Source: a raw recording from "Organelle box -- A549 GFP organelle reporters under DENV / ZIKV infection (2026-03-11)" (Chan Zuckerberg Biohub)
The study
Live A549 human lung adenocarcinoma cells, each well carrying one GFP-tagged organelle marker, are imaged in 3D every 6 h on a spinning-disk confocal: dengue-infected, Zika-infected or uninfected (two replicate wells).

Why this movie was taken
It is one of 9 dengue fields (well C3) filmed with this marker, part of a collection for comparing organelles across conditions; it was not chosen for what it shows. Left panel: GFP-tagged PNPLA2, a lipid-droplet marker, as a maximum projection that may not span the cells' whole depth. Right panel: label-free phase of the same field, one plane. No channel reports which cells are infected. Only 4 frames: 0, 6, 12 and 18 h after the first frame. Virus was added before filming, by a few hours; exact delay and dose are not given. Scale 0.353 µm per pixel. GFP is reduced in size and shown with gamma 0.7 and fixed contrast; the brightest parts can saturate. Bleaching, drift and focus are uncorrected. Cells can move, divide or detach unseen between frames. Fields of one well may overlap and are not independent replicates.

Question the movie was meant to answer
In a dengue-exposed well, do the PNPLA2 signal and the cells' number, shape or phase appearance change over 18 h, and if so, how and in which cells?

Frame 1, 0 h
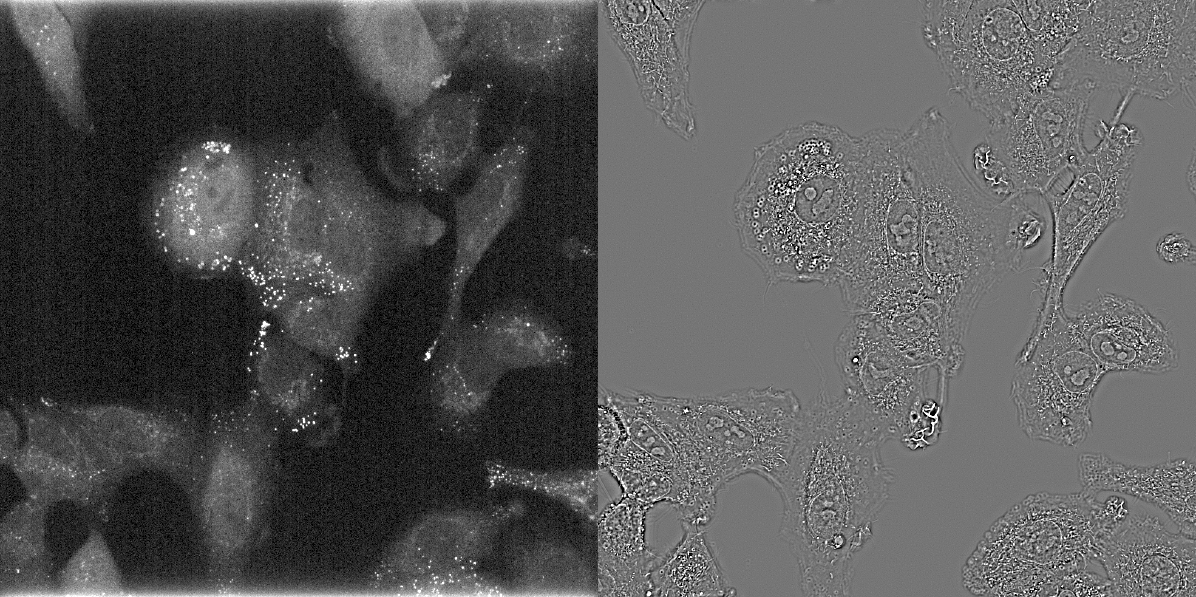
PNPLA2 (ATGL) is the lipase that starts triglyceride breakdown. It moves between cytosol and ER and the surface of lipid droplets, where ABHD5 activates it and the freed fatty acids can fuel mitochondria. In these A549 cells the tagged protein reports where the lipase sits, and only indirectly how much fat is stored. In other work dengue capsid coats droplets, and infected BHK cells held about three times more of them at 48 h [PMC2760139], whereas dengue-induced lipophagy shrank droplets and cut triglyceride [PMC3185800]. Either direction is therefore possible here.

At this first time point, some hours after virus was added, most cells are spread and attached, with intact nuclei and nucleoli in phase. PNPLA2 forms discrete puncta over a diffuse pool, and the cells differ widely: some hold dozens of puncta, often crowded at the periphery or cell tips, while neighbours have few. One broad cell at the edge of the central cluster stands out, with a strong diffuse pool and many round, ringed vesicles around its nucleus in phase. Its PNPLA2 puncta lie on such vesicles, so many of them are probably lipid droplets carrying the lipase rather than empty vacuoles. A few small, rounded, granular bodies are probably dying cells or remnants. With no infection marker and no earlier frame, none of this can be assigned to dengue.

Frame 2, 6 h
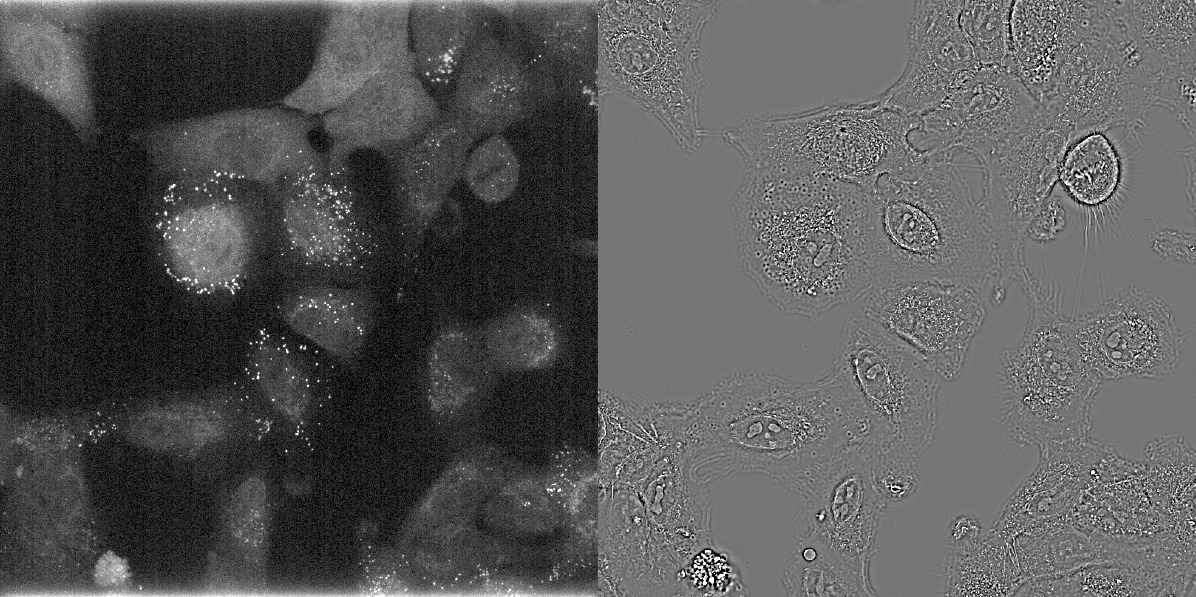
The droplet-associated PNPLA2 is being redistributed more than lost. In the central cluster, puncta that sat crowded at cell edges and tips are now mostly separate and scattered around the nuclei, while the cells themselves have shifted and spread apart. The field keeps nearly as many puncta as before, and the small fall per area of cell is no larger than in two of three uninfected fields. Droplets travel on microtubules and follow cell shape, so this probably reflects migration as much as any viral effect, and it gives no sign of wholesale lipophagy.

The broad vesiculated cell, judged by position, survives with about as many puncta, near 80. Its ringed phase vesicles now look like small dark dots spread through the cytoplasm, with PNPLA2 still on many of them. The droplets have probably dispersed; because their phase contrast has inverted, a different focal plane accounts for at least part of their smaller look. Its diffuse PNPLA2 is strongest around the nucleus, where the cell is probably thickest.

Near where the elongated cell lay, a cell has rounded up on retraction fibres. A straight bar across its middle excludes PNPLA2 and matches a dense bar in phase, as condensed chromosomes on a metaphase plate would, so it is probably dividing. A granular, rounded body at the lower edge is probably dying. Most cells remain spread with intact nuclei, so no general cytopathic effect is evident.

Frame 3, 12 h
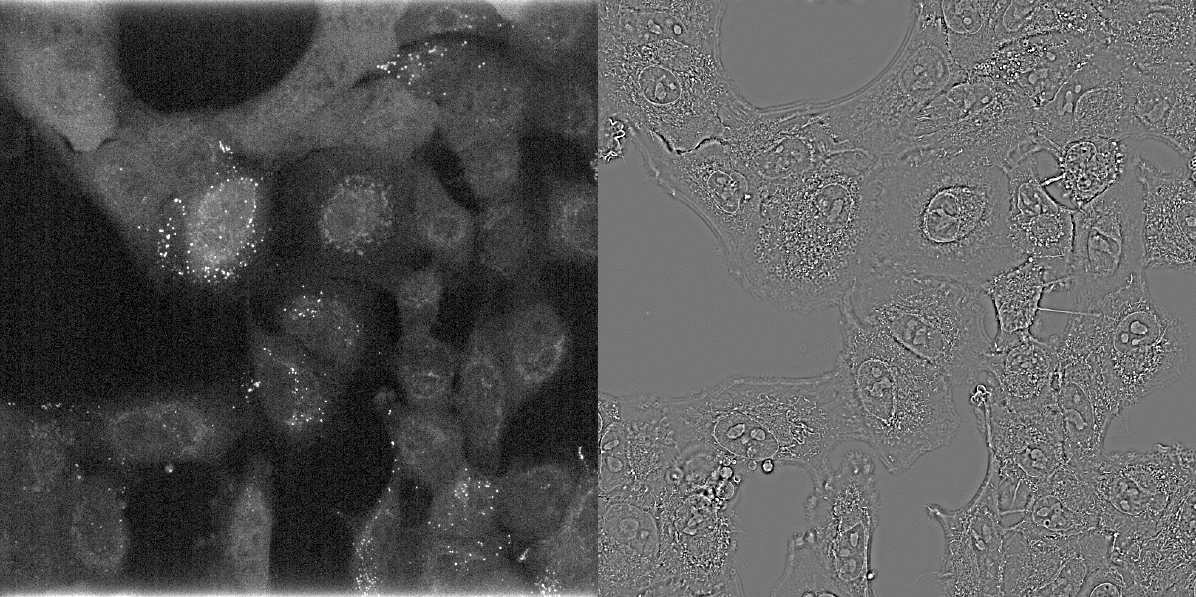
PNPLA2 is leaving the punctate state in several cells. The cell right of the vesiculated one, matched by position and its sharply outlined nucleus, held about 60 bright puncta at 6 h and now has almost none, only a dim, granular ring around the nucleus. The lower of the two cells beneath has lost about half of its puncta, while the vesiculated cell has slightly more than before. Those opposite outcomes, with the diffuse signal unchanged across the field, argue against bleaching or focus alone. Droplets may have been consumed, by lipolysis or lipophagy, or the lipase may have left them, perhaps for ER. Puncta per area of cell fall by about 30% here and 40% in two other fields of this dengue well over these 6 h, but change little or rise in three uninfected fields. That fits an effect of infection, but it is one well and no cell is marked as infected.

The population is growing denser, with many small cells filling the right side, through division, immigration or both. The cell in probable metaphase is no longer recognisable and may have divided, though no daughters can be traced; two granular, retracted cells, one at its former place, are either not yet spread or stressed. The upper cells have joined into a sheet with a smooth, concave free edge, suggesting tension along it. The dying body at the lower edge is no longer distinct, and round vesicles, possibly its fragments, lie nearby. Visible death remains scattered.

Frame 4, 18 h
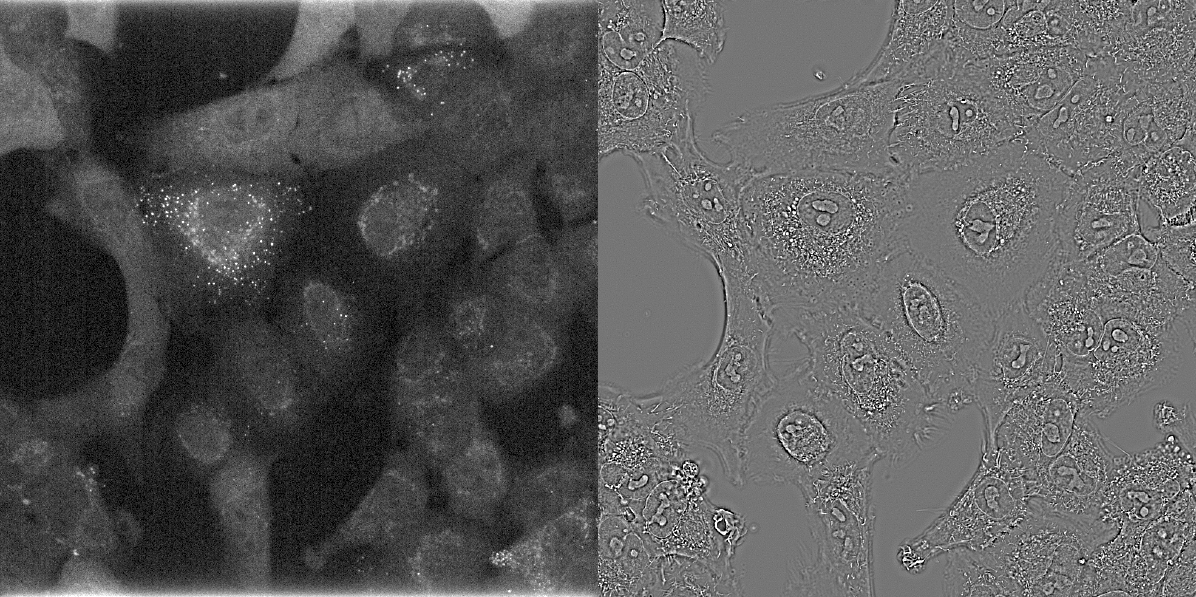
PNPLA2 is redistributing differently in neighbouring cells. In the vesiculated cell, matched by position, the diffuse pool that covered the nucleus at 12 h now forms a granular perinuclear crescent, surrounded by more numerous, fainter puncta, about 150 against 100, reaching into its spread cytoplasm. Phase granules pack the same zone. The lipase is probably loading onto many small droplets, with some on ER; new droplets, fragmentation of larger ones, or flattening of the cell could each explain this.

Its right-hand neighbour has not recovered: its PNPLA2 still forms a dim, granular perinuclear ring, with only a few slightly brighter granules on one side, so the loss of puncta has lasted at least 6 h. The two cells below, if the same ones, now hold far fewer bright puncta, continuing the decline seen at 12 h. Across the field puncta per area of cell have fallen a little further, as in the other two fields of this well, by about 15%; uninfected fields lost 2 to 13% over the same time.

Elongated cells now link the sheet to the lower group, closing the open area at the side down to a smaller, rounded gap. The two granular, retracted cells are no longer recognisable, and blebbed bodies persist at the lower left. Most cells remain spread with intact nuclei, so droplet-loaded lipase has declined in many cells without general cytopathic effect. Which of them are infected is unknown.

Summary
PNPLA2 is the lipase that starts triglyceride breakdown, shuttling between a cytosol/ER pool and lipid-droplet surfaces. Its puncta therefore show where the lipase is loaded, and only indirectly how much fat is stored. At 0 h the cells differed widely, with puncta often crowded at cell edges and tips. By 6 h puncta in the central cells were mostly scattered around nuclei as the cells shifted, with little change in number, and one cell nearby had rounded up, probably in metaphase. By 12 h one central cell, full of puncta at 6 h, kept only a dim perinuclear ring, and it had not recovered at 18 h. The two cells below, if correctly matched, lost most bright puncta between 6 and 18 h. The broad vesiculated cell did the opposite, going from about 80 puncta at 0 and 6 h to about 150 fainter ones around a perinuclear crescent at 18 h. Meanwhile the population became denser, and deaths stayed scattered.

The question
Yes, things changed, and the main change differs from uninfected wells. Puncta per area of cell fell by about half over 18 h, mostly by 12 h, while the diffuse signal stayed level. In two other fields of this dengue well they fell by about 60%; in three fields from two uninfected wells they fell by 0 to 30%, and there total puncta rose as cells filled the field. That fits less droplet-loaded lipase after dengue exposure, with droplet consumption or lipase release as possible causes. It is still one well, its fields may overlap, and no marker shows which cells are infected. Cells also responded individually: loss in one central cell and two below, gain in the vesiculated cell. Bleaching or focus alone would not explain such opposite outcomes in neighbours. Cell number rose, from roughly two dozen to nearly forty nuclei by eye, through division, immigration or both, and cells spread into sheets; uninfected fields filled in too. Phase showed isolated granular, retracted or blebbed cells, but no general cytopathic effect.

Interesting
First, the fall in puncta in all three dengue fields, chiefly between 6 and 12 h. Lipophagy is known to deplete droplets in dengue infection [PMC3185800], though another study found more droplets in infected cells [PMC2760139]. My confidence is good in the difference between these fields, low in the cause. More wells, with NS3 or dsRNA staining and a neutral-lipid dye, would test whether infected cells lose fat or only droplet-bound lipase.

Second, cells with a sharply outlined nucleus and smooth, spread periphery: at least two at 6 h and about three at 18 h. Two that were rich in puncta at 6 h later lost most bright ones, leaving perinuclear PNPLA2 in the central cell. Flaviviruses are known to remodel perinuclear ER, so these may be infected, but a similar cell appears in an uninfected field, and flattening could look the same. My confidence is low. NS3 or dsRNA staining with an ER marker would test it.

Third, upper-sheet cells with a strong diffuse pool carry few puncta at every time, as do bright cells in an uninfected field, so this is probably not viral. High lipase may itself remove droplets: in other cells extra PNPLA2 depletes or shrinks them [PMC7316345, PMC3138737]. The vesiculated cell, both bright and loaded, is the exception. A neutral-lipid dye, oleate feeding and ABHD5 staining would separate lipase level from droplet supply.

